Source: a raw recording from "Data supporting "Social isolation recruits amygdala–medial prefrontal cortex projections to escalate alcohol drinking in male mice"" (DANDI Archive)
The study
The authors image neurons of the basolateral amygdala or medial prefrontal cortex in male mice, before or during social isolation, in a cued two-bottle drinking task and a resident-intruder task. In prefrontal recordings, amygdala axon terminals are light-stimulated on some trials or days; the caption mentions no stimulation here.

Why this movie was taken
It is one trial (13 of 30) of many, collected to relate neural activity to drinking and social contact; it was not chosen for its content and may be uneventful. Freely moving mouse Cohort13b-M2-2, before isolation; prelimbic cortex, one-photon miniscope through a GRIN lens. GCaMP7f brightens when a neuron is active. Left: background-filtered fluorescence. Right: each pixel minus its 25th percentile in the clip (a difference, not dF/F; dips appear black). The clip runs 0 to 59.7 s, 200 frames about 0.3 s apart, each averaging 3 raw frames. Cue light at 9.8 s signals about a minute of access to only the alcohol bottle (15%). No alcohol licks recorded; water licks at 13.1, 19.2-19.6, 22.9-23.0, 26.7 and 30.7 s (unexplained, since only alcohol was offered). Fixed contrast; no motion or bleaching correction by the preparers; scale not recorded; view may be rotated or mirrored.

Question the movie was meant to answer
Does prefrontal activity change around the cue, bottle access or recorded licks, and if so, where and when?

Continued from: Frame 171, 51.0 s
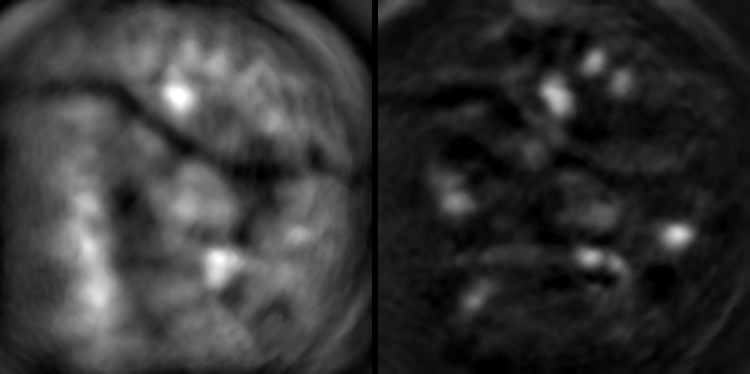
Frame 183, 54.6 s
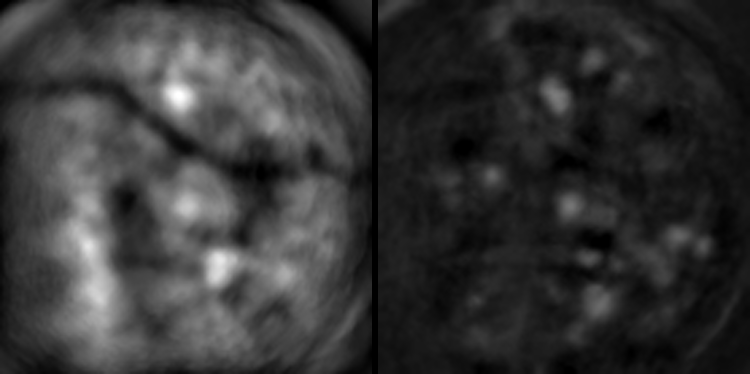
The prelimbic network's strongest members quieten while weaker neurons join in turn, more than 20 s after the last recorded lick. The far-flank cell nearer the vessel dims steadily from 51.0 s, as do the brightest soma and the two neurons beyond it, while the upper- and mid-column pair fades mostly by 52.8 s. These declines fit slackening firing and calcium clearance.

Meanwhile, a soma in the central cluster, the central cell that was strong near 2-3 s, emerges from diffuse signal by 51.6-52.2 s and stays raised through 54.6 s, also standing out in the fluorescence view, so it probably keeps firing. The small cell between the column and this soma appears by 53.4 s, as does a neighbour of the far-flank cell toward the rim. A cell below the bright soma is faint at 53.4 s and clear by 54.0 s.

The doubtful spot on the bright soma weakens as the streak and vessel bands clear by 54.6 s, so movement probably contributed, although the faint remnant may be neuronal. Without licks, ongoing turnover or other behaviour remains the likelier explanation.

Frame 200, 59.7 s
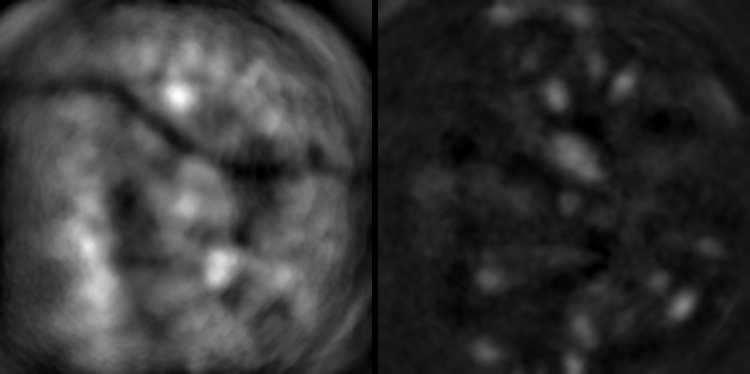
The prelimbic network ends the clip still passing activity between neurons, 24-29 s after the last recorded lick. The far-flank cell farther from the vessel, the one active near 18, 27 and 33 s, rises from 54.9 s to a peak near 56.1 s, then dims, while the flank cell seen at 51.0 s keeps fading. The brightest soma flares by 55.2 s. A neuron beyond that soma jumps between 55.5 and 56.4 s, stays intense to 57.0 s and fades slowly, fitting a burst followed by calcium clearance. As the far-flank cell declines, a neighbour toward the rim appears by 57.9 s and strengthens. Two low-field cells also join by 57.9 s; low-column and upper-edge cells stand out by 59.7 s.

Beside the vessel, a compact signal grows to 57.0 s, then broadens along the vessel and persists. The compact part, where a cell flashed near 4.8 and 24 s, is probably neuronal; the broad part could be overlapping or out-of-focus cells, or reduced blood absorption. The doubtful spot on the bright soma swells with its dark partner at 55.5 s, then largely disappears, favouring movement.

Across the clip, the population turns over as much before the cue and long after the licks as around them, so this trial shows no population-wide cue or lick response. One mid-column cell is the exception worth testing: it rose just after the cue and with both lick bouts, though also at 50 s without either.

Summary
The prelimbic cortex combines excitatory and inhibitory neurons to help guide reward-seeking. Firing admits calcium, which brightens GCaMP7f; slow decay blends spikes into seconds-long signals.

Activity passed among small groups of neurons throughout. Scattered cells were active at 0.0 s, and the active set turned over several times before the 9.8 s cue. A mid-column cell jumped at 10.2-10.5 s; two small groups, near the brightest soma and in the middle of the field, then ramped from about 10.8-11.7 s and were strong at 13.8 s. A broader set joined around 19.2-21.3 s, column cells followed at 22-24 s, and activity then moved across the vessel by 27.0 s. The bright soma below the central cell rose sharply at 30.3-30.9 s. After a lull around 39-40 s, a compact cluster dominated at 41.7 s. Turnover continued to 59.7 s, when modest activity remained dispersed. Strong signals usually took 2.4-4.5 s to fall by half, slower than the indicator's own decay (about 0.3 s in PMC10060165), so firing probably slackened gradually. Brief brain movement made some faint signals doubtful.

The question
The movie answers this partly. The population as a whole shows no clear cue or lick response: cells rose at near their usual rate around these events. One mid-column cell is a candidate. It rose about 0.4-0.7 s after the cue, at the start of the four-lick bout (19.2 s) and just after the three-lick bout (23.1-23.7 s), but not at the single licks at 13.1, 26.7 and 30.7 s. Moving the event times through the clip never gave any cell three rises this large. Still, it was active at 0 s and rose again at 50.1 s with no recorded event, and it was picked out afterwards from about 60 signals, so cause is not shown. The groups strong at 13.8 s began ramping 1-2 s after the cue and before the first lick, so approach or a delayed cue effect is possible; the central one ramped again at 43-44 s without licks. The jump near 30.7 s began before that lick. Repeated trials and video are needed.

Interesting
1. The mid-column cell may respond to the cue and to lick bouts. Licking activates many prelimbic neurons in rats (PMC3622888). From about 37.5 to 49.8 s it lay slightly below its usual level, so it may also lose tonic firing. Confidence is low to moderate for the event link and low for the dip, since movement, neuropil or undershoot could contribute. Test: align unfiltered, motion-corrected traces of this cell to cues, lick bouts and single licks across the 30 trials.

2. Adjoining neurons often seemed to rise together or in succession (13.8 s; 41.7-49.5 s). Shared input or local connections could do this, but joint rises clearly exceeded chance only within about one cell width, where blurred, overlapping cells mimic it. Confidence is low. Test: extract single-cell signals and confirm with two-photon imaging.

3. Several neurons brightened over 2-3 s, including the central soma (11.1-14.4 s). This could reflect sustained firing during particular behaviours. I am fairly confident of the slow climbs, but not of their cause. Test: deconvolve full-rate traces, align them to behaviour video across trials, and check firing electrically.

